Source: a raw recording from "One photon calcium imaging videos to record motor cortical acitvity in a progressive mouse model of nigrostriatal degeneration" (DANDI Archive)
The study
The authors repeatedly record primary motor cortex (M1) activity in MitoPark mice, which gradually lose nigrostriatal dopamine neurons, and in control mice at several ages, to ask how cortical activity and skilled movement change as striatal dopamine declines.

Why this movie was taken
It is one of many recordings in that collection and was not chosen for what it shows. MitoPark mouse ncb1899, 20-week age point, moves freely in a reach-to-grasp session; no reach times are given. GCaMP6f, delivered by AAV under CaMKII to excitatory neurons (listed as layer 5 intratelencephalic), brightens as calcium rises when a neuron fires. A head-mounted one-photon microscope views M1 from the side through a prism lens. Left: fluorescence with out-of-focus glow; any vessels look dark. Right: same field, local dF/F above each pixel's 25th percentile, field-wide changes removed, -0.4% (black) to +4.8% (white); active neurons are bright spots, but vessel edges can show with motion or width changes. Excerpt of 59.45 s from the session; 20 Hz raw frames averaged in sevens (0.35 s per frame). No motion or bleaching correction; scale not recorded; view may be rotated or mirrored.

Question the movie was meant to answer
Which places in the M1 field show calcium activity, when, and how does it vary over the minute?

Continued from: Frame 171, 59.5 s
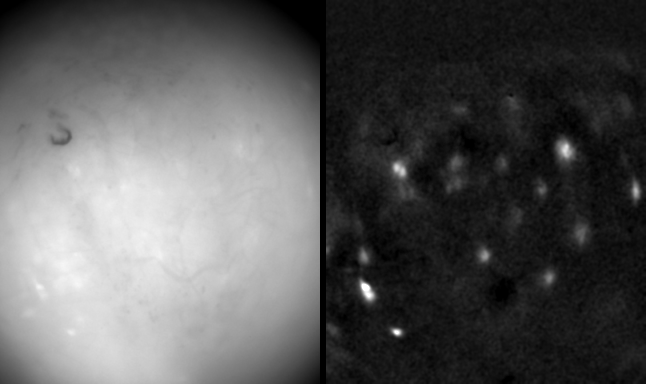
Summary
Excitatory M1 neurons combine thalamic and cortical inputs with local excitation, and GCaMP6f reports the calcium that enters during their bursts. Over this minute they fire in recurring, overlapping bouts with changing membership. Sparse activity at 0 s becomes a cluster episode by 2–5 s, then passes to other cells by 9.4 s and to a few strongly active somata by 14.3 s. Much of the population quiets from 17.5 to 22 s. Local bouts follow from 24 s, with the quietest moment near 27.3 s, then a distributed phase at about 29–36 s, in which the large lower-field soma stays active as others take turns. Another bout peaks near 44–45.5 s and fades to a low at 49.3–49.7 s. Further bouts rise at 50.4 s, crest near 54.9 s, and begin again after 57.4 s. Slow declines may be tapering firing or slow calcium clearance. Cell-specific drive explains most of the pattern. A common drive is not shown: well-separated cells coincide no more than independent ones would, though total fluorescence rises weakly with the active area.

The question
The movie answers this partly. Calcium activity appears in the cluster, near the dark ring, at mid-field, in the lower field and toward the far side. It moves among these within seconds, as frames at 14.3, 31.1, 44.1 and 59.5 s show. Sharp somata change independently while the field shifts by less than a quarter of a pixel, so neural activity is the best explanation. Timing is clear to about 0.35 s, but spike counts, cell identities and depths are not, and the brightest cells exceed the display range. Broad glows remain ambiguous, and quiet areas may be unlabelled or out of focus. One bright spot at the lower margin drifts down over most of the minute, unlike a burst. Two control recordings differ from each other in how closely cells coincide, one with more motion, so activity cannot be linked to reaching or dopamine loss.

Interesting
First, some dark patches mark active sites. At 0 s they lie where the lower-field, broad upper and one cluster source later brighten, away from obvious vessels, and the lower-field site is dark again at 57–59.5 s. These neurons are probably silent then, below a 25th-percentile baseline raised by frequent activity. Other patches, as in the cluster at 46.5 s, mostly reflect bright neighbours and local subtraction. Confidence is moderate. Source extraction with a lower-percentile baseline would test it.

Second, neighbouring somata can hand over activity, as near 16 s in the cluster and 30–33 s near the dark ring. Yet the ring pair rises together at 54–55 s, and very close neighbours are less often opposed than distant cells, although shared blur may contribute. Changing separate inputs therefore fit better than fixed lateral inhibition. Silencing interneurons would test it.

Third, some cells rejoin separate bouts. The small sharp cluster soma peaks near 12.6, 17.8, 33.6, 45.5 and 52.1 s but is silent at 59.5 s; another sharp soma farther below peaks near 45.5, 52.5, 54.9 and 58.8 s. Recurrence is fairly certain, ensemble membership is not; longer recordings with synchronized behaviour would test it.

